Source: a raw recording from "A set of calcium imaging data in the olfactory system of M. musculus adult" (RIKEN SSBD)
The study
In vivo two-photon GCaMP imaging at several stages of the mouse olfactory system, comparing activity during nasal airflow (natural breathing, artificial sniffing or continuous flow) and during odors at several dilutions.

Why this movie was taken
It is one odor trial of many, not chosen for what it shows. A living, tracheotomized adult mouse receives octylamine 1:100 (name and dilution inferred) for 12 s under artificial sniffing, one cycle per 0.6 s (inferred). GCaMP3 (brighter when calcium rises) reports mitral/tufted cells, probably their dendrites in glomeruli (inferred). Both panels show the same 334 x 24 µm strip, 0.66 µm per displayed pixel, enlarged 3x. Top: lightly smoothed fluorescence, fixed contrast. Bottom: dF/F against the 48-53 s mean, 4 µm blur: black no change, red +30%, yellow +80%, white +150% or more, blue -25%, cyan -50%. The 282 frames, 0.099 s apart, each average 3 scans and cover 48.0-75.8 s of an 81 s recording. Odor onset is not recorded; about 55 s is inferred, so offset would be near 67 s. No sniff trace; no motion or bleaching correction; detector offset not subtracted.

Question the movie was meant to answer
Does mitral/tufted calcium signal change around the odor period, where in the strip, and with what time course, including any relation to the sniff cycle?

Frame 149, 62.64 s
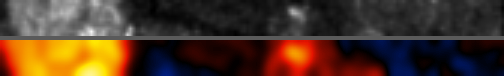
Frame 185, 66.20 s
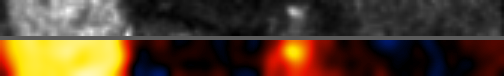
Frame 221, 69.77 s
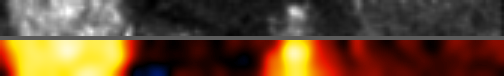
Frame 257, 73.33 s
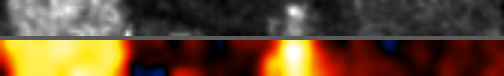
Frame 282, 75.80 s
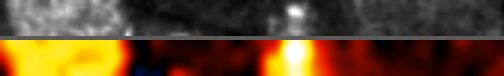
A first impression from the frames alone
The mid-strip site grows after the expected offset and overtakes the first territory. The mid-strip tufts average about +65% late in the odor and climb to about +120-130% after 67 s, with the core near +150% at 75.80 s, while the first territory eases to +83%. The weaker responder during odor therefore becomes the stronger one afterwards, in repeat trials as well (notes). An off-type increase is not expected from odor washout alone. Inference: release from inhibition, a receptor better driven by low or lingering octylamine, or slower accumulation at this site. A high-affinity receptor could be near block or strong adaptation at full odor and recover as concentration falls.

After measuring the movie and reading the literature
Small smell-responsive site grows after odor ends
In four of four repeats from one imaged field, about 12 seconds after an amine odor response begins, when the odor is presumably switched off, one small spot in the mouse's first smell-processing brain region roughly doubles its calcium signal and stops following the sniffs, while a larger neighboring spot rises only briefly and then fades.

What could not be tested comes first. There is no odor or flow sensor, sensory-axon recording, dilution series, inhibition block or z-stack, so the cause is inference, and four repeats of one field cannot speak for glomeruli in general.

In 4 of 4 octylamine trials a large first territory and a small mid-strip site brighten together and follow each 0.6 s sniff, while a right-hand territory dims slightly at first. At 67.3-67.6 s, 12.1-12.3 s after the response begins, the right territory steps up. I read this as odor offset.

The mid site then climbs at 9-11 units per second, above every in-odor window tested in 4 of 4 trials, and settles at 2.1-2.3 times its late-odor change; the first territory ends at 0.83-1.11 times. Removing clipped pixels or comparing pixels of matched brightness leaves this intact. Image shifts are below 1 µm. Three-scan averaging, the display scale and the excerpt do not create it, since both sites pass through the same processing; however, the excerpt stops at 75.8 s, so recovery is unseen.

Several measurements narrow the first reading. The first territory also rises after offset, by 3-31% at 68-70 s, before falling. Overtaking holds in 4 of 4 trials as dF/F but in 2 of 4 as absolute change, with parity in the other two. Fitted breakpoints preceded the step in 3 of 4 trials, so onset of the rise is known only to about a second.

Sniff modulation adds information. It drops from about 15 to 1-3 units in the first territory and from 7-8 to about 1 at mid, while the right territory keeps its 1.66 Hz rhythm, 4 of 4. The sniff rhythm thus apparently continued but no longer brought odor-driven pulses. A second quiet patch did not keep a clear rhythm, and indicator compression could contribute at mid.

Lingering octylamine with a mid site limited at full odor is the best account, about 45%. Release from inhibition alone and self-sustained bulb activity remain serious rivals.

The nearest paper opened, PMC8059884, reports slow, tonic and slowly returning glutamate input to mitral/tufted dendrites. Left as new is one site doubling after offset while its neighbor fades. Patterson 2013 on afterimages and the probable source paper were unreadable, and either may already contain this. I score it a repeatable, moderately interesting case of a known kind.

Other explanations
1. Release from lateral or intraglomerular inhibition alone (about 18%). For: right-hand step in 4 of 4, and the first territory also gains 3-31%. Against: drive must persist 8 s; mid rises more slowly than the step. Needed test (GABA block) not run.
2. Self-sustained mitral/tufted discharge or "afterimage" with no odor left (about 17%). For: elevated activity without odor-driven sniff modulation. Against: growth to twice the in-odor level must be explained. Needed test (axon imaging) not run.
3. Delivery artefact: continuous leak or changed flow at switching (about 10%). For: no flow or odor sensor. Against: odor arriving with each sniff should stay sniff-modulated, and the right-hand rhythm persists.
4. Slow metabolite or mucus product driving mid (about 7%). For: preprint ties metabolite signals to slow, weakly modulated responses. Against: mid responds from the first sniff and is strongly locked during odor; that work concerns esters and aldehydes.
5. Slow accumulation unrelated to offset (about 2%): mid slope exceeds every in-odor window in 4 of 4.
6. Motion, focus, clipping, spill-over or display (about 1%): sub-micron shifts; result unchanged without clipped pixels and in brightness-matched pixels; the first territory falls while mid holds. Z-drift has no structural marker.

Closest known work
Nearest opened: PMC8059884 (passages). Same: glutamate input to mitral/tufted dendrites can facilitate slowly, return slowly after offset, or be tonic, by glomerulus and odor. Differs: passages read show no responding glomerulus doubling after offset while a neighbor fades. That contrast, with loss of odor-driven sniff modulation, is what is left as new.
PMC3578271 (opened): OFF calcium responses in juxtaglomerular neurons, tested with stimulus duration. Differs: transient, separate interneurons.
PMC13684750 (opened; preprint): metabolite signals slow and weakly sniff-modulated. Differs: during odor; esters and aldehydes.
PMC7198493 (opened): depolarization silencing of receptor neurons, mainly without OMP; wild-type cells resist it.
PMC6597857 (opened): mitral excitation can outlast receptor input.
PMC8474650, PMC4585128, opened: adaptation or habituation, reduced later responses.
PMC7335155 (opened): mixture antagonism; no offset rebound in the words searched.
PMC4219419, PMC5890244 (opened): nothing relevant to offset in the words searched.
Not opened: Patterson 2013 "odor afterimage" PMC3761593 (unavailable) and Matsumoto 2009 persistent discharge of mitral cells (reference only). By title these may be closer than any paper read.

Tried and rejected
Breakpoint fits to mid gave 66.2-68.0 s, smeared by sniff modulation, and in 3 of 4 trials fell before the right-hand step; window slopes were used instead. Post-offset phases at responding sites were inconsistent and are not used. Mid half-rise is not tightly locked to the step: lag 1.1-1.9 s.

Corrected from the first version: the first territory's rise is 3-31%, not 10-25%; right-hand post-offset modulation is 1.5-2.0 units in one long window; another non-responding patch (left2) did not keep a clear rhythm throughout (odor 0.19 in 29, post 0.63), so persistence is claimed for the right territory only.

The first reader's percentages were not recovered from the color scale; absolute dF/F is not claimed.

